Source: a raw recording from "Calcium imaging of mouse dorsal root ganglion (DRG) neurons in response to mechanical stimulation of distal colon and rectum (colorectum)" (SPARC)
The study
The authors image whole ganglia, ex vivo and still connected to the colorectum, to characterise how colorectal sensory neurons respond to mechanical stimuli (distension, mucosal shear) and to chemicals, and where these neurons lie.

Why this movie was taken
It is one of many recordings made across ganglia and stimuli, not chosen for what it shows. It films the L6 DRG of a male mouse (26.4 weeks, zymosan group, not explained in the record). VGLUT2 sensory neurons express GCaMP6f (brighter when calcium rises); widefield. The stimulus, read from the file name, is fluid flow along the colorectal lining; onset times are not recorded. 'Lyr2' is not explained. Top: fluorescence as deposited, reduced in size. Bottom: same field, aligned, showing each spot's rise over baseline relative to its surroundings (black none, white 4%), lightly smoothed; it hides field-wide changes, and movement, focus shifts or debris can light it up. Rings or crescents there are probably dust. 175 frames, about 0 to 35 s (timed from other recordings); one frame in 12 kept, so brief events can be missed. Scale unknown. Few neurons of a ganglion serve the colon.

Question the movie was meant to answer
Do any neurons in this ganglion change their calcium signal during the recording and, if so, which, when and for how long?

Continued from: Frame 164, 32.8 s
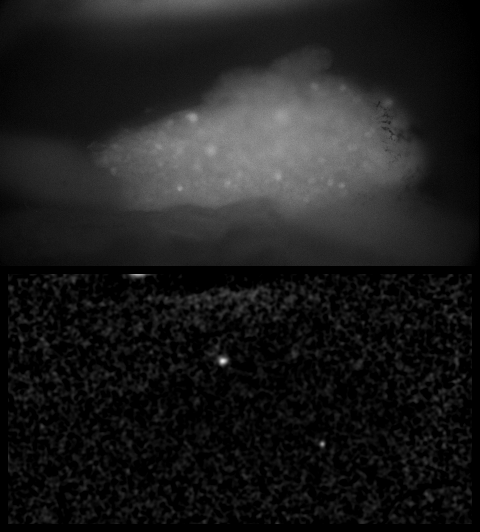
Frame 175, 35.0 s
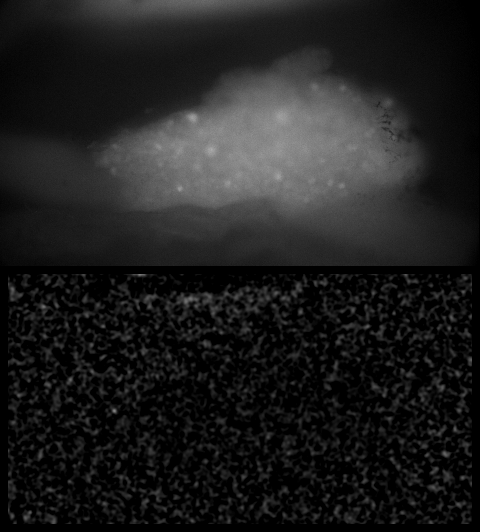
The upper-margin neuron, between the lobe and the tapered end, stops firing and clears its calcium. Its soma falls from about 6% above baseline at 32.8 s to 2.5% at 33.2 s and near baseline by 34.0 to 34.2 s, closing an episode of about 3.5 s. The third cell, inward of the lower-margin neuron, falls from 3% to about 1% by 33.2 s and is lost by about 34 s. The preparation is now almost still, so these declines reflect calcium clearance, not movement. The lower-margin neuron stays silent.

The mid-ganglion soma gives two more small pulses of about 2%, at 33.2 and 34.4 s. Because they continue after the jostling has stopped, they are more likely firing than displacement.

A tiny spot emerges at the tapered end from about 33.6 s and strengthens to 35.0 s, near the early candidate there. Low-rate firing is possible, but its brightness varied with the ganglion's position earlier, so edge movement is too.

Overall, several neurons fired in separate, brief episodes at different times. With flow onset unrecorded, and with activity continuing once the tissue is still, none of this shows a response to shear.

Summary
DRG somata report events in their distant endings: spikes invade the soma, calcium enters and GCaMP6f brightens, then dims as calcium is cleared. The ganglion was quiet and nearly still at first. From about 6.5 s it jostled slightly and repeatedly until about 32.6 s.

A small neuron near the lower margin fired first, at 11.1 s, then at 14.5, 16.7, 17.9 and 19.3 s, and once more at 28.4 s. Each transient rose by 4 to 8% within 0.2 s and decayed with a time constant of 0.5 to 1 s. A mid-ganglion neuron pulsed more slowly, near 15.5, 24.3, 27.4 and 30.8 s, and a neuron below the lobe was active from 21.5 to about 25 s. An upper-margin neuron, between the lobe and tapered end, gave the longest strong rise, from about 30.5 to 34 s. A third cell, inward of the lower-margin one, rose with it. Streaks at the pigmented end and changes at the border of the neighbouring tissue fit movement.

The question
Yes, several neurons change their calcium. The lower-margin cell fires six times between 11.1 and 28.4 s, each transient lasting about 1 s, with a run from 14.5 to about 21 s; the 18.3 and 19.7 s frames show it active and 26.4 s silent. The upper-margin cell responds once, for about 3.5 s, peaking near 8% at 31.4 to 32.6 s, and the cell inward of the lower margin for about 2.5 to 3 s at 3 to 4%. The mid-ganglion cell gives pulses of 2 to 4% lasting roughly 1 to 2.5 s, and the cell below the lobe one fluctuating episode of about 3.5 s. These rises are present in the fluorescence itself, though too small to see by eye, and do not track the jostling. Less certain are two spots between lobe and pigment, raised by only 1 to 2% from about 8 to 29 s. Flow onset is unrecorded, so no cell can be called shear-sensitive from this movie alone.

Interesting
1. The most active neuron is probably not driven by shear. A soma in the lower-margin cell's place fires similar transients in the five other recordings of this ganglion examined, with flow or distension, often before the tissue moves; the mid-ganglion cell behaves likewise. I am confident of the firing and fairly confident that it is ongoing discharge. Zymosan may promote it, which is a guess; recordings without stimulation in untreated mice, and cutting the pelvic nerve, would test that.

2. The best candidate for a stimulus-linked response is weak: the spot between lobe and pigment nearest the pigment. A soma in its place brightens stepwise, by up to about 10%, in two recordings that are probably graded distension, and here it is raised by about 1.5% during most of the jostling. Afferents that answer both distension and shear are known in mouse L6 as muscular-mucosal (PMC6513768). Confidence is low, because displacement could add to so small a signal and another flow recording shows little there. Timed, repeated flow at one focus would settle it.

3. The jostling probably comes from flow delivery. It is rhythmic in all four flow recordings examined, slower and stepwise in the two distension ones, and stops abruptly here. Logging the pump with the camera would test this and give the missing onset. In injured ganglia, movement of blood vessels can itself excite sensory neurons (PMC12140901), so flow through a disconnected colon would be a useful control.

